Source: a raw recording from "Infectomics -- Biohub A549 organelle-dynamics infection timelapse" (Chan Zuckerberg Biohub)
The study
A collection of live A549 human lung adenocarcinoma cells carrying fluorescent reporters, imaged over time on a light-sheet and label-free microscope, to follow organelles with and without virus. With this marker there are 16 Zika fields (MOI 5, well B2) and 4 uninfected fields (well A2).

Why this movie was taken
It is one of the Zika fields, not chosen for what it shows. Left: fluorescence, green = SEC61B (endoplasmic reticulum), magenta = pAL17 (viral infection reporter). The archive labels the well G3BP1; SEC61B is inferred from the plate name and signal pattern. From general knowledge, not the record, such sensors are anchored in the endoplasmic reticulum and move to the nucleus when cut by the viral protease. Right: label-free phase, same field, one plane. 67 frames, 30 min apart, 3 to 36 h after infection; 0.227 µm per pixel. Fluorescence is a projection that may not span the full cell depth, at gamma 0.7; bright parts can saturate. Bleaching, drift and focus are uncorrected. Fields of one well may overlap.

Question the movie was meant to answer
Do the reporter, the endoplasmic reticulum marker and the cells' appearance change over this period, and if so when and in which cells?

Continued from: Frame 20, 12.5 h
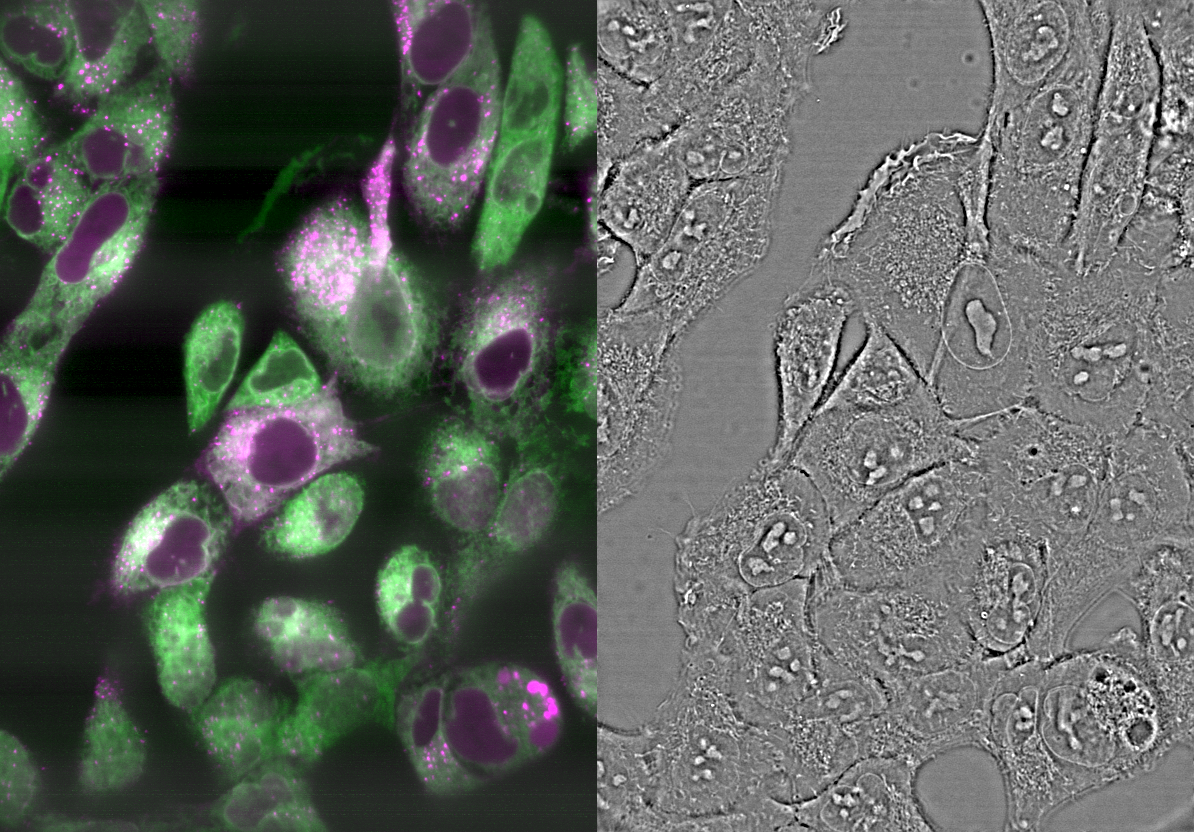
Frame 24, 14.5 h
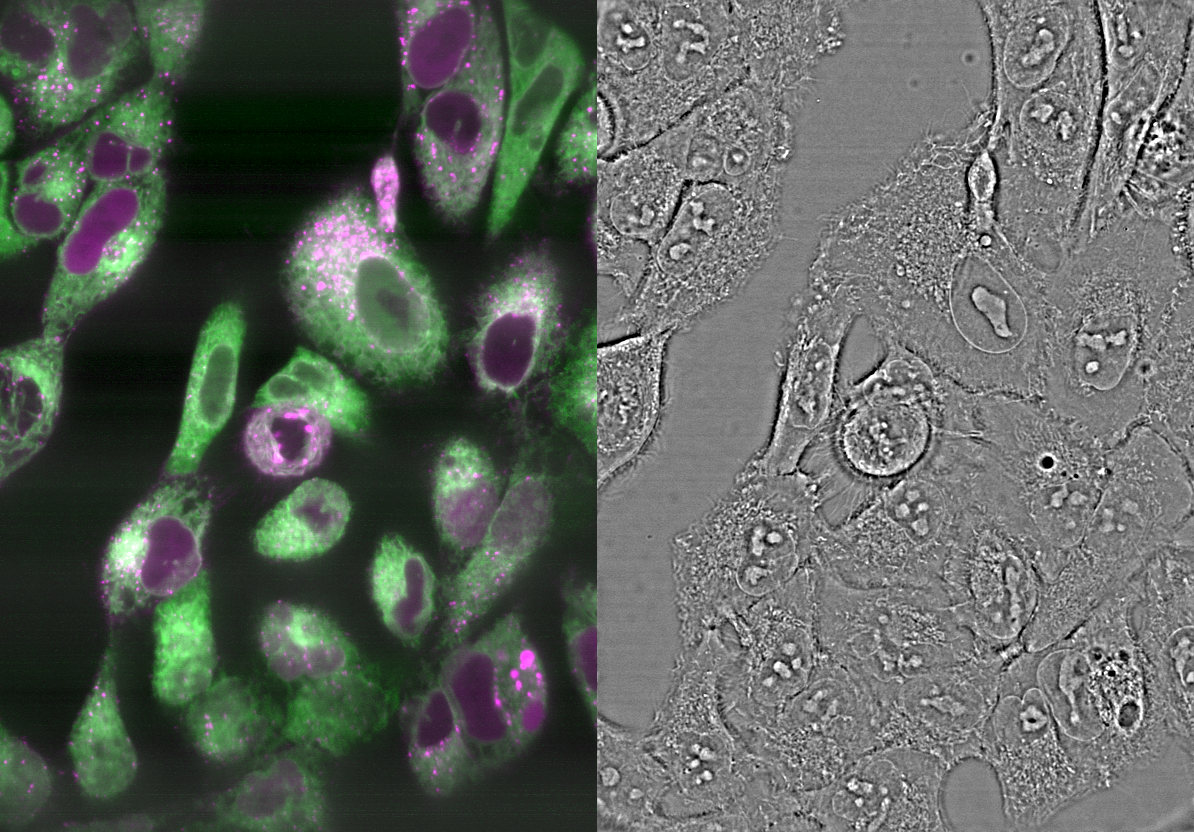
The first convincing nuclear reporter rise is under way. In the elongated cell across the gap, the reporter in the nucleus grows by about a third between 12.5 and 14.5 h and now exceeds its 3 h level, while SEC61B over the same nucleus stays flat. ER sliding off the nucleus would have changed SEC61B too, so early release by viral protease is the better reading, though infection is not shown directly.

Division continues. A reporter-rich cell bordering the triangular daughter enters mitosis: its nucleus gains a small notch at 13.5 h; by 14.0 h an ER- and reporter-rich fold cuts deeply into it, while nucleoli fade in phase. By 14.5 h it is round, held by retraction fibres, with SEC61B and reporter around an irregular clearing, presumably chromosomes and spindle. The elongated cell's neighbour along the gap probably follows: by 14.5 h its margin has drawn in and ER strands cross its nuclear area.

The bilobed nucleus in the lower cluster becomes a curved band without the cell rounding, favouring mechanical indentation over early mitosis. The reporter-rich process shortens into a compact body, separate from the bright patch, so it is probably a retracting process or cell fragment. The stressed cell keeps its vacuoles and reporter clumps.

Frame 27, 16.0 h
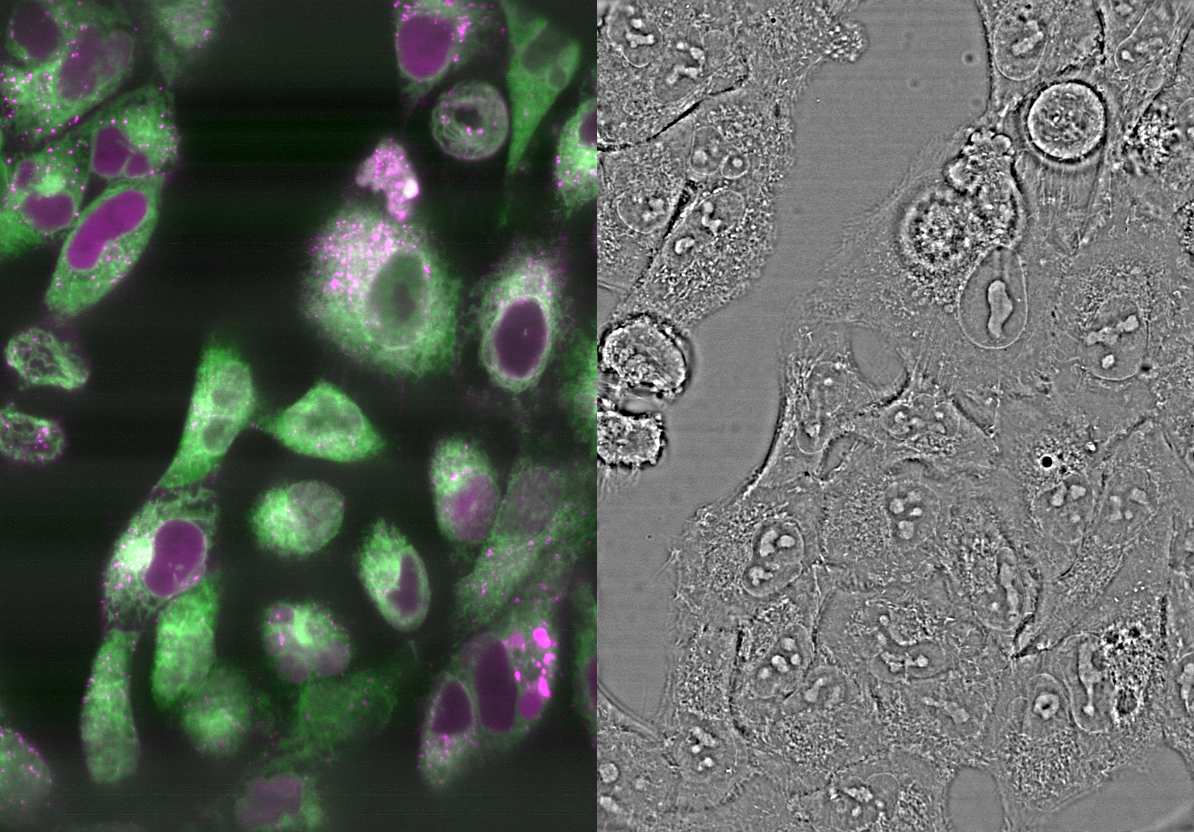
Mitosis continues, but one dividing cell has lost its hold on the substrate and is drifting over its neighbours. The reporter-rich cell that was round at 14.5 h lies out of focus above its neighbour at 15.0 h. At 15.5 h a similar defocused body is over the brightest reporter cell, and at 16.0 h a granular, lobed body has settled there beside the compact reporter-rich body. This is probably the same cell moving rather than dying, since rounding leaves only retraction fibres as anchors. No daughters are visible yet.

The suspected cell across the gap did enter mitosis: round at 15.0-15.5 h, split into two daughters with coarse ER strands by 16.0 h. A third cell, beside the spindle-shaped SEC61B-rich pair, has an ER-lined dent in its nucleus at 15.0 h; by 15.5 h that nucleus gives way to a rosette of chromosomes in phase, and by 16.0 h the cell is round.

Nuclear reporter in the elongated cell across the gap rises by another third since 14.5 h, still with no change in SEC61B over it, and a smaller rise begins in a neighbour. This strengthens the case for protease release in a few cells. The stressed cell's reporter clumps enlarge but stay over its vacuoles.

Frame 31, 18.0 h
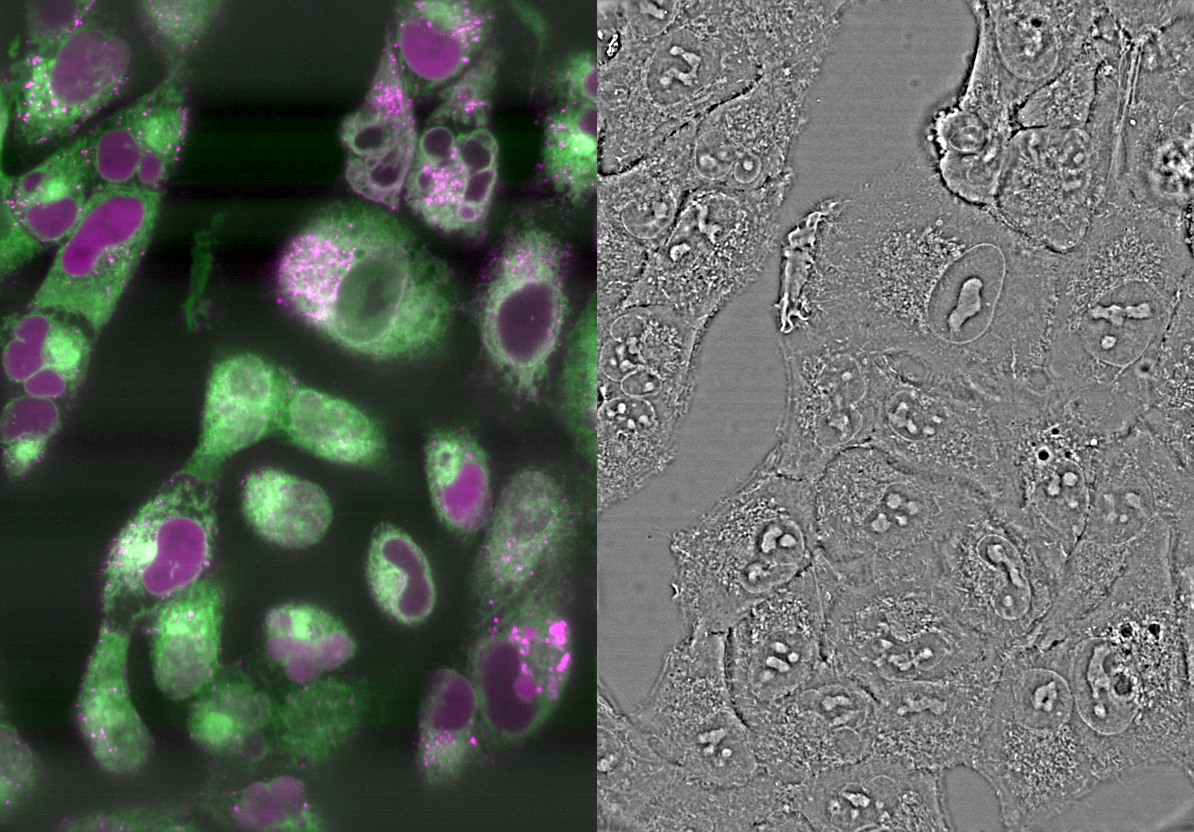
Nuclear reporter is now rising in several cells. Between 16.0 and 18.0 h it climbs by roughly 40-60% in the gap-side cell with a folded nucleus and in a cell bordering the third mitosis, while SEC61B over those nuclei stays nearly flat. In a small cell below the brightest one the nucleus also brightens and sharpens, partly because ER moves off it. The daughters across the gap flatten by 17.0 h with reporter-filled, lobed nuclei, and SEC61B gathers into a compact mass in the nuclear hollow. In other work, Zika replication membranes cluster on one side of the nucleus in A549 cells (PMC13288479), so infection is plausible, though re-import of reporter present before division could contribute.

Next to the brightest cell two cells are leaving mitosis. One, rich in reporter and with a lobed nucleus, is probably the drifting mitotic cell resettled, perhaps with the compact body. The third mitotic cell turns irregular at 16.5 h, and by 17.0-17.5 h a furrow sets apart a small part with no clear nucleus. The larger part holds several compartments at 18.0 h, fitting unjoined lobes or micronuclei after an uneven division.

In the stressed cell, a reporter-filled body overlaps the nucleus beside a phase-dark vacuole, still more like vacuolar accumulation.

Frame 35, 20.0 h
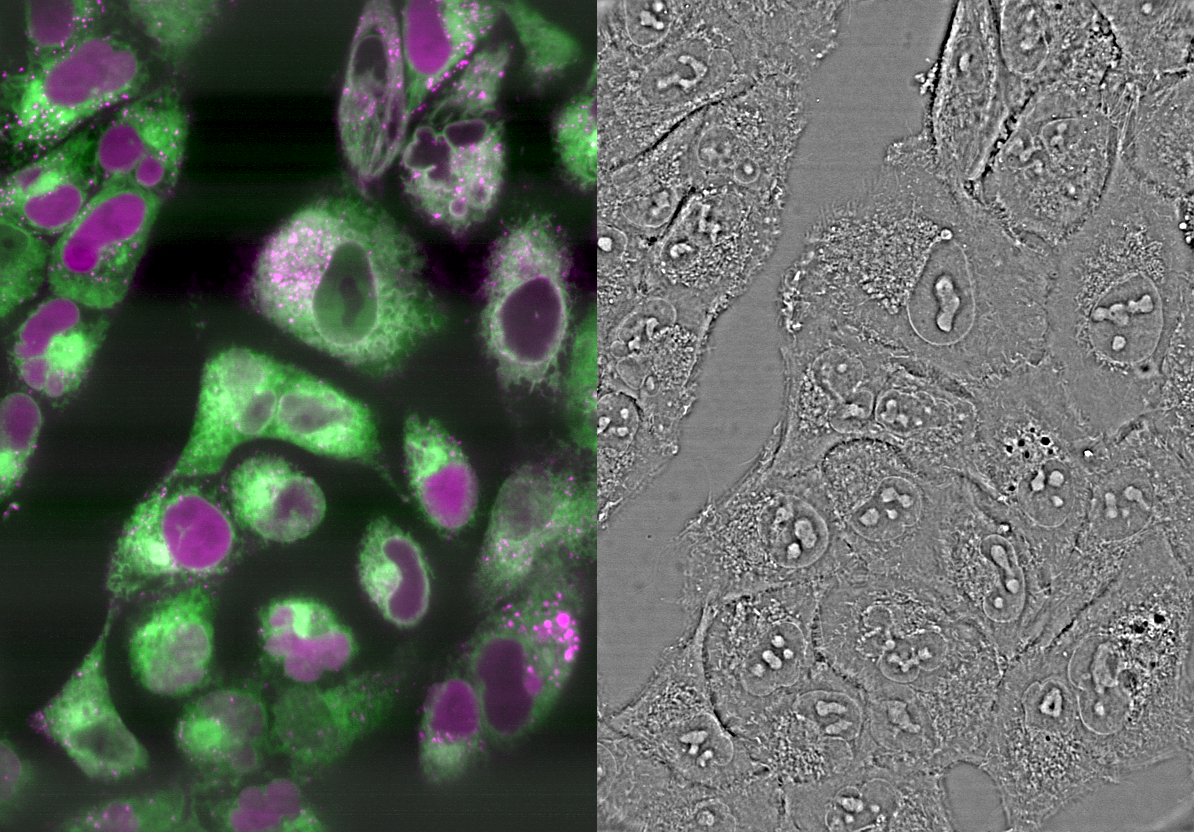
The multi-compartment cell beside the brightest reporter cell is reassembling its nucleus slowly: SEC61B-lined compartments press together by 19.0 h, and several join into one lobed nucleus by 20.0 h, with one or two small ones still separate. The furrow that set off its small neighbour fades in phase by about 20.0 h, so cytokinesis may have regressed. The probable resettled mitotic cell stretches into a spindle with long ER folds, so it is alive and respreading.

Nuclear reporter keeps rising: by about a quarter since 18.0 h in the gap-side cell with a folded nucleus, and by about a third in the stressed cell's immediate neighbour, with SEC61B over both nuclei steady. Flattening or unmasking would not readily do this, so protease cutting is the likelier cause. Compact SEC61B masses sit beside nuclei in the gap-side cell, the daughters across the gap and parts of the lower cluster, so ER remodelling is already visible. The small cell below the brightest one keeps its strong nuclear reporter and gains phase-dark vacuoles or droplets.

In the stressed cell, the reporter body leaves the nuclear area while clumps stay among the vacuoles, again supporting vacuolar accumulation. The brightest cell's ruffle shrinks, re-extends and disappears by 20.0 h; its nucleus still lacks reporter.

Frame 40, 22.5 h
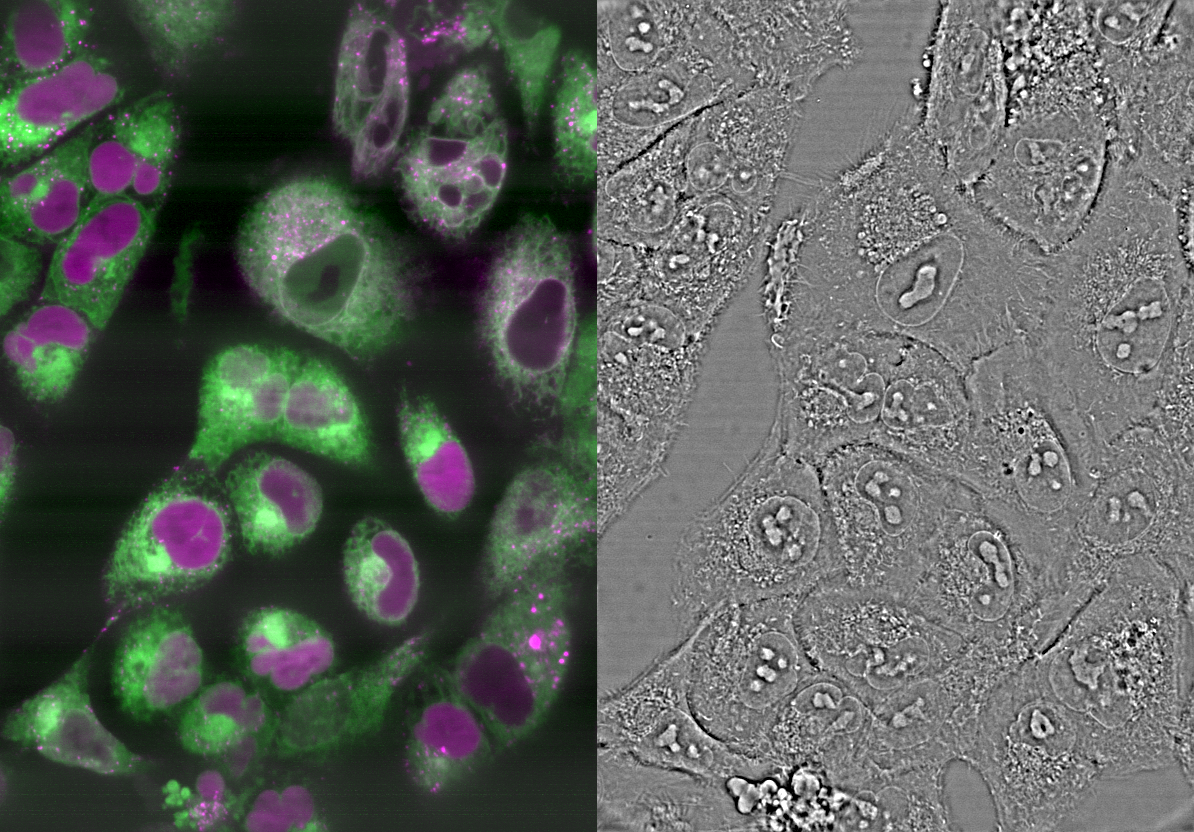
Two cells are breaking down, the first clear deaths since early in the movie. The cell beside the spindle-shaped one loses its strong nuclear reporter by 21.0 h, shows a large smooth vacuole or bleb in phase at 21.5 h, and is refractile granules with scattered reporter puncta by 22.5 h. It died from interphase with a reporter-filled nucleus, so virus is plausible and failed division is not. At the lower edge, a cluster of SEC61B- and reporter-filled globules appears at 22.5 h, resembling apoptotic bodies, though it may have drifted in.

In the small round cell below the two edge daughters, now pressed together, SEC61B gathers into a dense juxtanuclear mass and the nucleus becomes kidney-shaped, with its reporter clearer. In other work Zika draws ER into a dense central region (PMC7708840), so infection is plausible here as in the cells that already show such masses, but in this nucleus ER moving off could also unmask reporter.

The cell with lobed nuclei again shows several separate compartments, so my fusion reading was premature; stable multinucleation is likelier. The stressed cell's reporter clumps dwindle, partly with a brightness step shared by all fields near 20.5 h. The brightest cell ruffles across the gap, its nucleus still reporter-poor.

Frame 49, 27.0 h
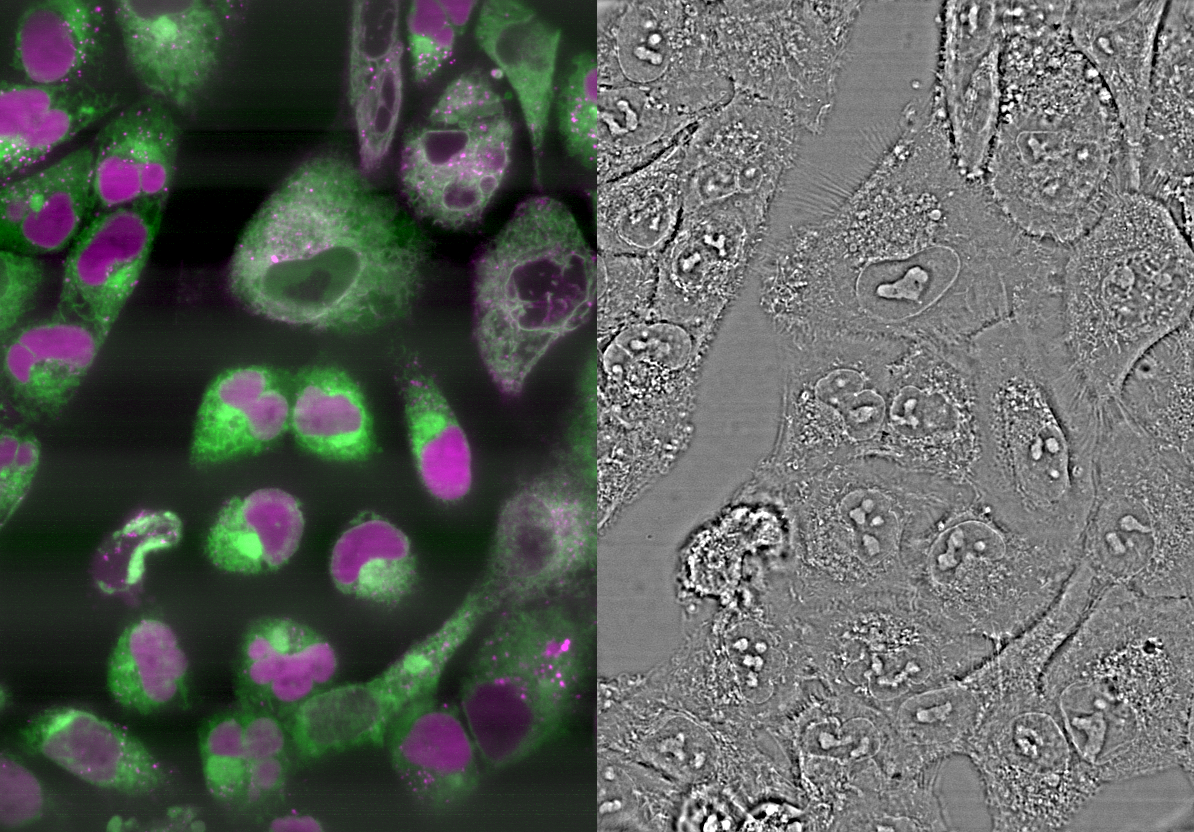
Many cells now show an ER rearrangement consistent with Zika infection, and one such cell rounds up. In the small round cell and its kidney-nucleus neighbour, SEC61B forms a compact mass in the nuclear hollow while phase still shows spread cytoplasm, so the ER is contracting rather than the whole cell. Nuclear reporter is strong in many such cells. Uninfected fields filmed in parallel keep spread ER and only baseline nuclear reporter at this time, so protease cutting and viral ER remodelling are the best reading, though individual cells are not stained for virus.

The cell beside the gap had a reporter-filled nucleus with a branching ER fold, which deepens by 24.0 h as nucleoli fade. By 24.5-25.0 h its reporter is dispersed, and it then stays round on retraction fibres until 26.5 h, so this is probably mitosis, with its SEC61B clumped to one side. About two hours round is longer than the hour or so of earlier divisions here. At 27.0 h it is irregular and granular, and whether it is cleaving or dying is unclear.

The reporter-poor cell across from the brightest cell has ER strands over its nucleus at 27.0 h, probably entering mitosis. The two edge daughters, pressed together, show separate ER territories again.

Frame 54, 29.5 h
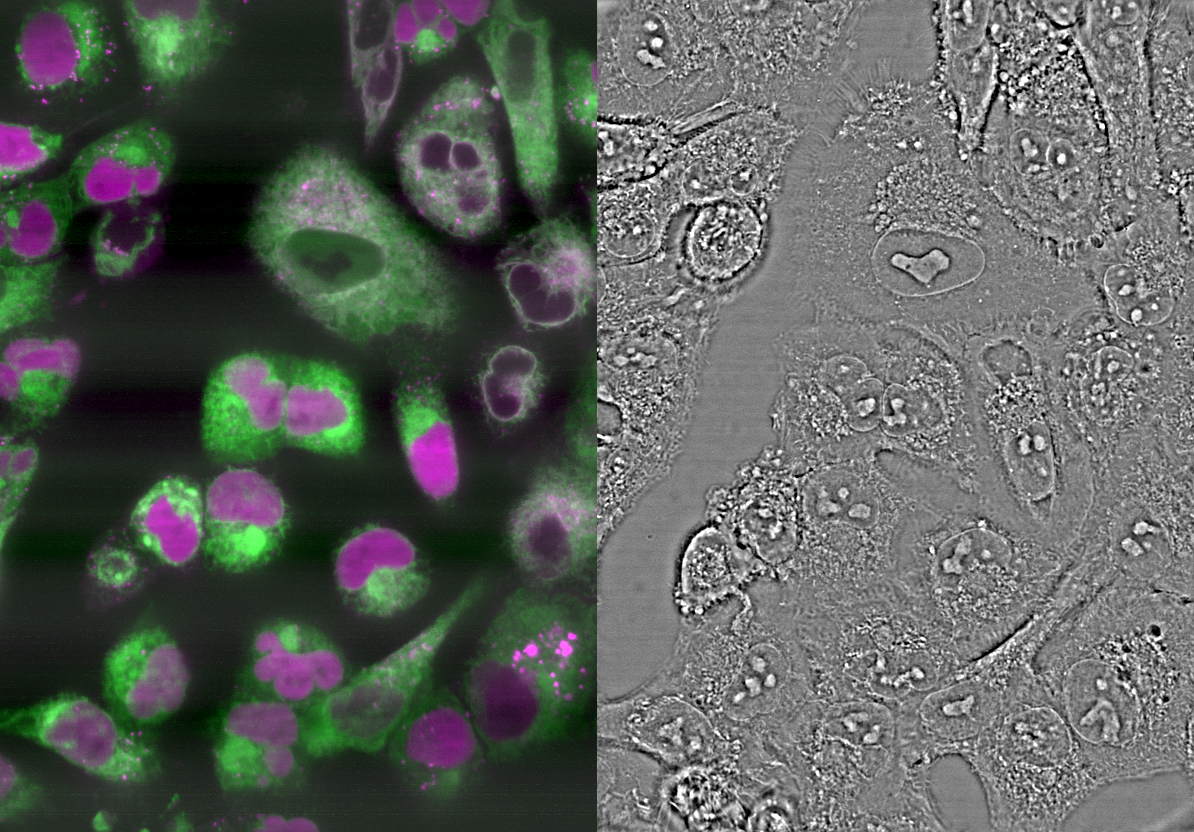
Three divisions now show how the reporter behaves when the nuclear envelope opens. The reporter-poor cell I suspected was entering mitosis rounds up at 27.5 h and is two daughters by 28.0 h. SEC61B encloses lobed nuclei by 28.5 h, and these smooth into larger compartments by 29.5 h. They stay reporter-poor although reporter lies on the surrounding ER, so mitosis alone does not load nuclei.

The granular cell at the gap has divided rather than died, after a long mitosis: at 27.5 h it has separated into rounded bodies, and by 28.0 h one has a reporter-filled nucleus, then respreads. Such rapid recapture fits a soluble, import-competent pool, probably cut reporter. Its companion stays small and refractile, perhaps a failing daughter or fragment.

A cell bordering the gap loses its reporter-filled nucleus at 28.0 h, then stays round through 29.5 h with ER around a cleared centre. This is probably prolonged mitosis, though death is possible. Elsewhere, compact ER and strong nuclear reporter persist.

